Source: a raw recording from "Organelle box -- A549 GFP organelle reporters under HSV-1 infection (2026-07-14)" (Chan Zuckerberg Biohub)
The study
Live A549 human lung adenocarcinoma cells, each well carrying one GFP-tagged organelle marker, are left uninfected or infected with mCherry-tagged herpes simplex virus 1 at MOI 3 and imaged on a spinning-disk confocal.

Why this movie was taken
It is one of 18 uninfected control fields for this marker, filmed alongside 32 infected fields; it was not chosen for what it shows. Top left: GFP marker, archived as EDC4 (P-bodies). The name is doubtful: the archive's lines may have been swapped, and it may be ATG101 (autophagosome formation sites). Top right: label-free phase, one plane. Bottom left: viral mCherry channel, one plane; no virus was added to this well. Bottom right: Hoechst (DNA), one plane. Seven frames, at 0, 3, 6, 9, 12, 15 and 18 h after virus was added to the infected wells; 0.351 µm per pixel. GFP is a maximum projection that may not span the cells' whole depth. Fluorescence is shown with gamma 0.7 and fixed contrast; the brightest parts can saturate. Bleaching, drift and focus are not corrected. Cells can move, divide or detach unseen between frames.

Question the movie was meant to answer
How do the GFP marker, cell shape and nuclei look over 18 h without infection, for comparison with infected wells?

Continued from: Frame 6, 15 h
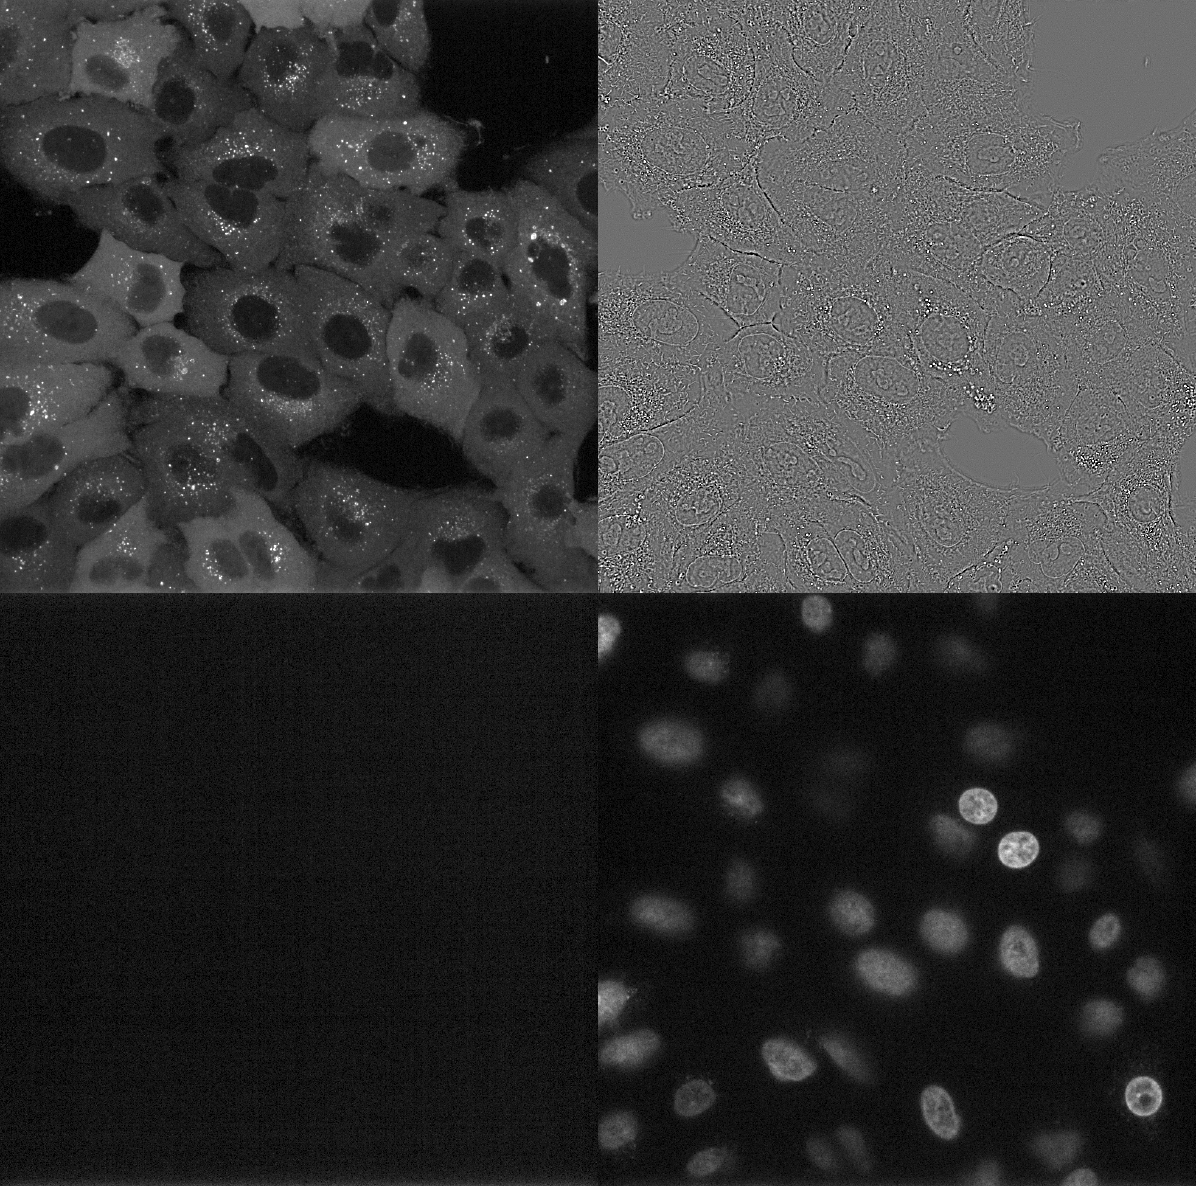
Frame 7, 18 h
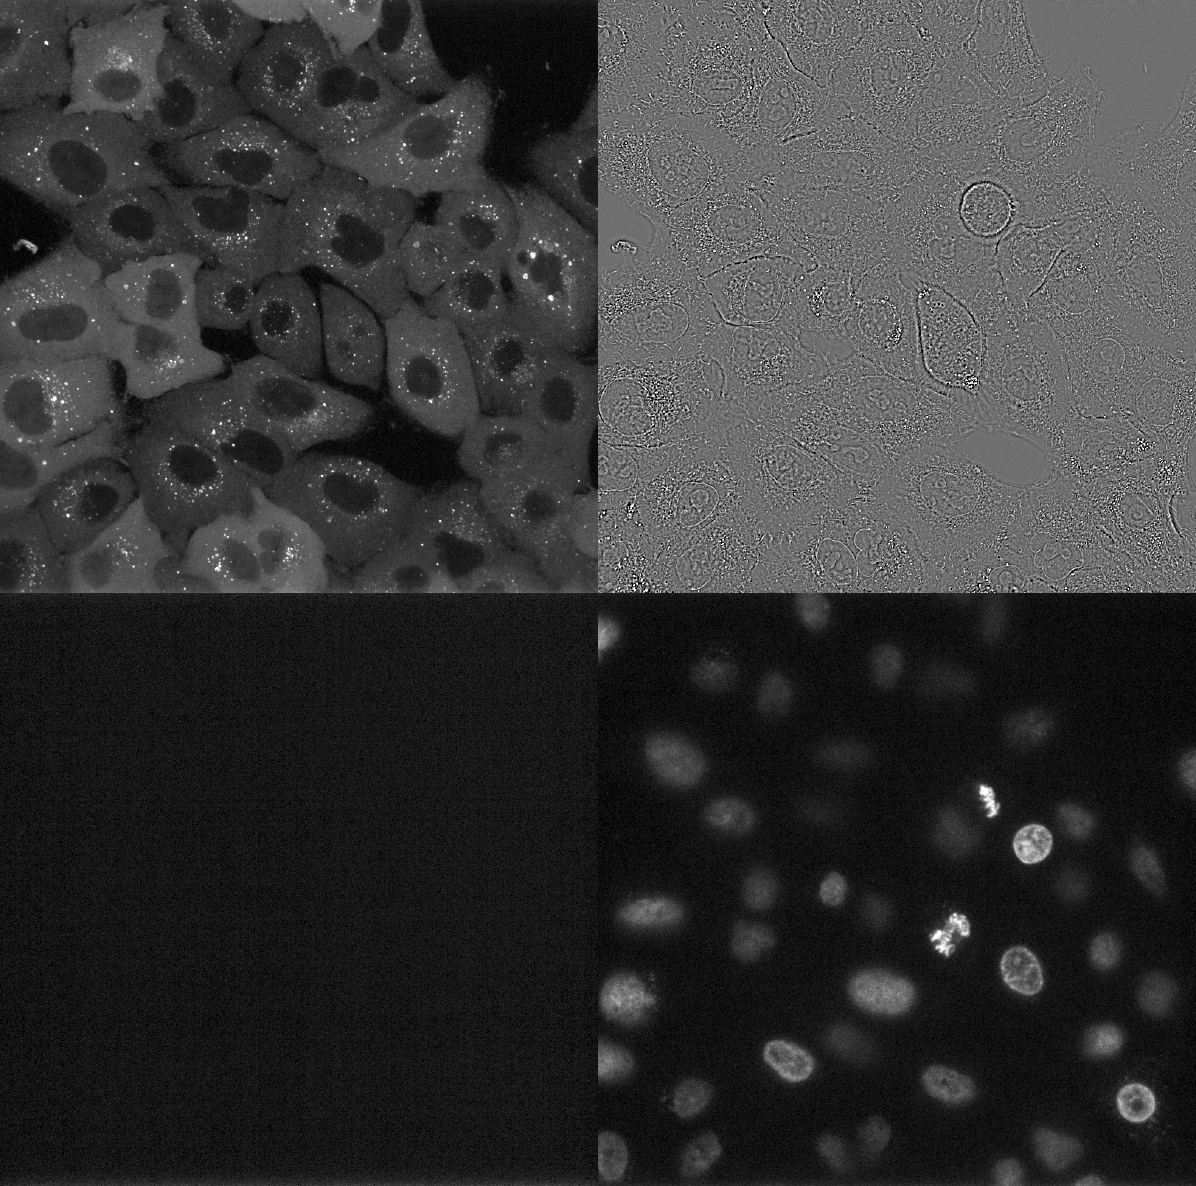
Division continues, with cells at three stages. One central cell has entered mitosis: its chromosomes are condensed into two irregular clumps, so prometaphase or early anaphase, and its body has narrowed and pulled away from its neighbours. Its marker shows no dark nuclear outline, as expected after envelope breakdown, yet it keeps about 11 of the 18 distinct puncta it had at 15 h, so dispersal is partial at this stage. A small cell above it has rounded to about 18 µm and holds an edge-on metaphase plate; its round, coarsely textured nucleus at 15 h was probably late G2 or prophase. It has no distinct marker signal, perhaps from low expression or lying above the projected planes, so it says nothing about puncta.

Left of these, a large cell has become two small ones already carrying perinuclear puncta, together about as many as their mother. The lower-edge pair still shows no clear border, so failed cytokinesis is possible.

Interphase cells keep their puncta, and spreading narrows the lower gap. Over these three hours, division makes the clearest marker and nuclear changes without virus; the marker's identity remains unresolved.

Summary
These uninfected A549 cells crawl, spread and divide, turning loose islands into a nearly continuous sheet: cover rises from about 52% to 86% of the field by 18 h, and visible nuclei from about 30 to the mid-40s, partly through division, although cells can also enter the field. The marker keeps a diffuse, nucleus-sparing pool and mostly perinuclear puncta in interphase cells throughout.

Two things change the puncta. Across the field, they fall by about a quarter per cell area in the first 3 h and about 40% by 18 h, while their total stays near 1,000 to 1,200 and the diffuse pool drops less than 10%; spreading cells and more, smaller cells share them out. In single cells, mitosis disperses them. A right-island cell probably divides by 3 h. The kite-shaped cell's daughters at 9 h together carry their mother's number. At 12 h a metaphase cell has lost nearly all of about 48 distinct puncta, and by 15 h its daughters hold about 40. The two pairs that stay puncta-poor came from puncta-poor mothers. At 18 h a central mitotic cell keeps about 11 of 18, so loss is partial at that stage, while a rounded metaphase cell lacks distinct marker signal. Together these suggest reversible loss during division, probably reflecting cell-cycle control.

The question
The movie answers this clearly for ordinary appearance and partly for quantitative comparison. Without infection, interphase cells stay attached, spread and become crowded; nuclei stay mostly oval and intact, with some lobed, notched or sharply rimmed; puncta levels differ between cells (all frames). Puncta density falls early here and in three other uninfected fields, so infected wells must be compared at matched times. Division adds small paired nuclei, condensed chromatin, rounding and diffuse marker (9, 12 and 18 h), so these features alone cannot indicate infection. In one infected field, by contrast, cover drops from 79% to 36% by 12 h and Hoechst collapses to the rims of many nuclei. The viral channel stays at background here.

One field, maximum-projected marker and single-plane Hoechst limit puncta counts and nuclear measurements. Three-hour gaps hide most mitoses. EDC4 and ATG101 remain unresolved. Dozens of puncta per cell exceed the 3 to 9 P-bodies usual in mammalian cells (PMC3534667), and a hollow, marker-lined ring about 2 µm across at 3 h fits a vesicle better, but one ring is weak evidence.

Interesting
1. A right-edge cell builds up unusually large, bright marker bodies beside its lobed nucleus: the largest grows from about 2 µm² at 9 h to 3 at 15 h and 4 at 18 h. They could be coalesced condensates, aggregates or lysosomal material. The enlargement is fairly certain, its cause unknown. Co-stain for DCP1A, LC3 and LAMP1, and measure recovery after photobleaching.

2. The right-island daughters from 0–3 h may divide again soon: their nuclei grow from about 90 and 115 µm² at 3 h to nearly 130 at 15 h, one reaches metaphase at 18 h, and its probable sister has coarse chromatin. That implies a 15–18 h cycle, probably fast for A549. My confidence is moderate: the nuclei barely move between frames, but the first mitosis was not seen, and sharp chromatin is a weak G2 sign, since a similar lower-right nucleus persists without visible division. Track at 10-minute intervals with a FUCCI reporter.

3. The lower-edge pair shares cytoplasm without a clear border at 15 and 18 h, suggesting delayed or failed cytokinesis. My confidence is moderate for the missing border, low for failure. Image membrane and midbody markers.

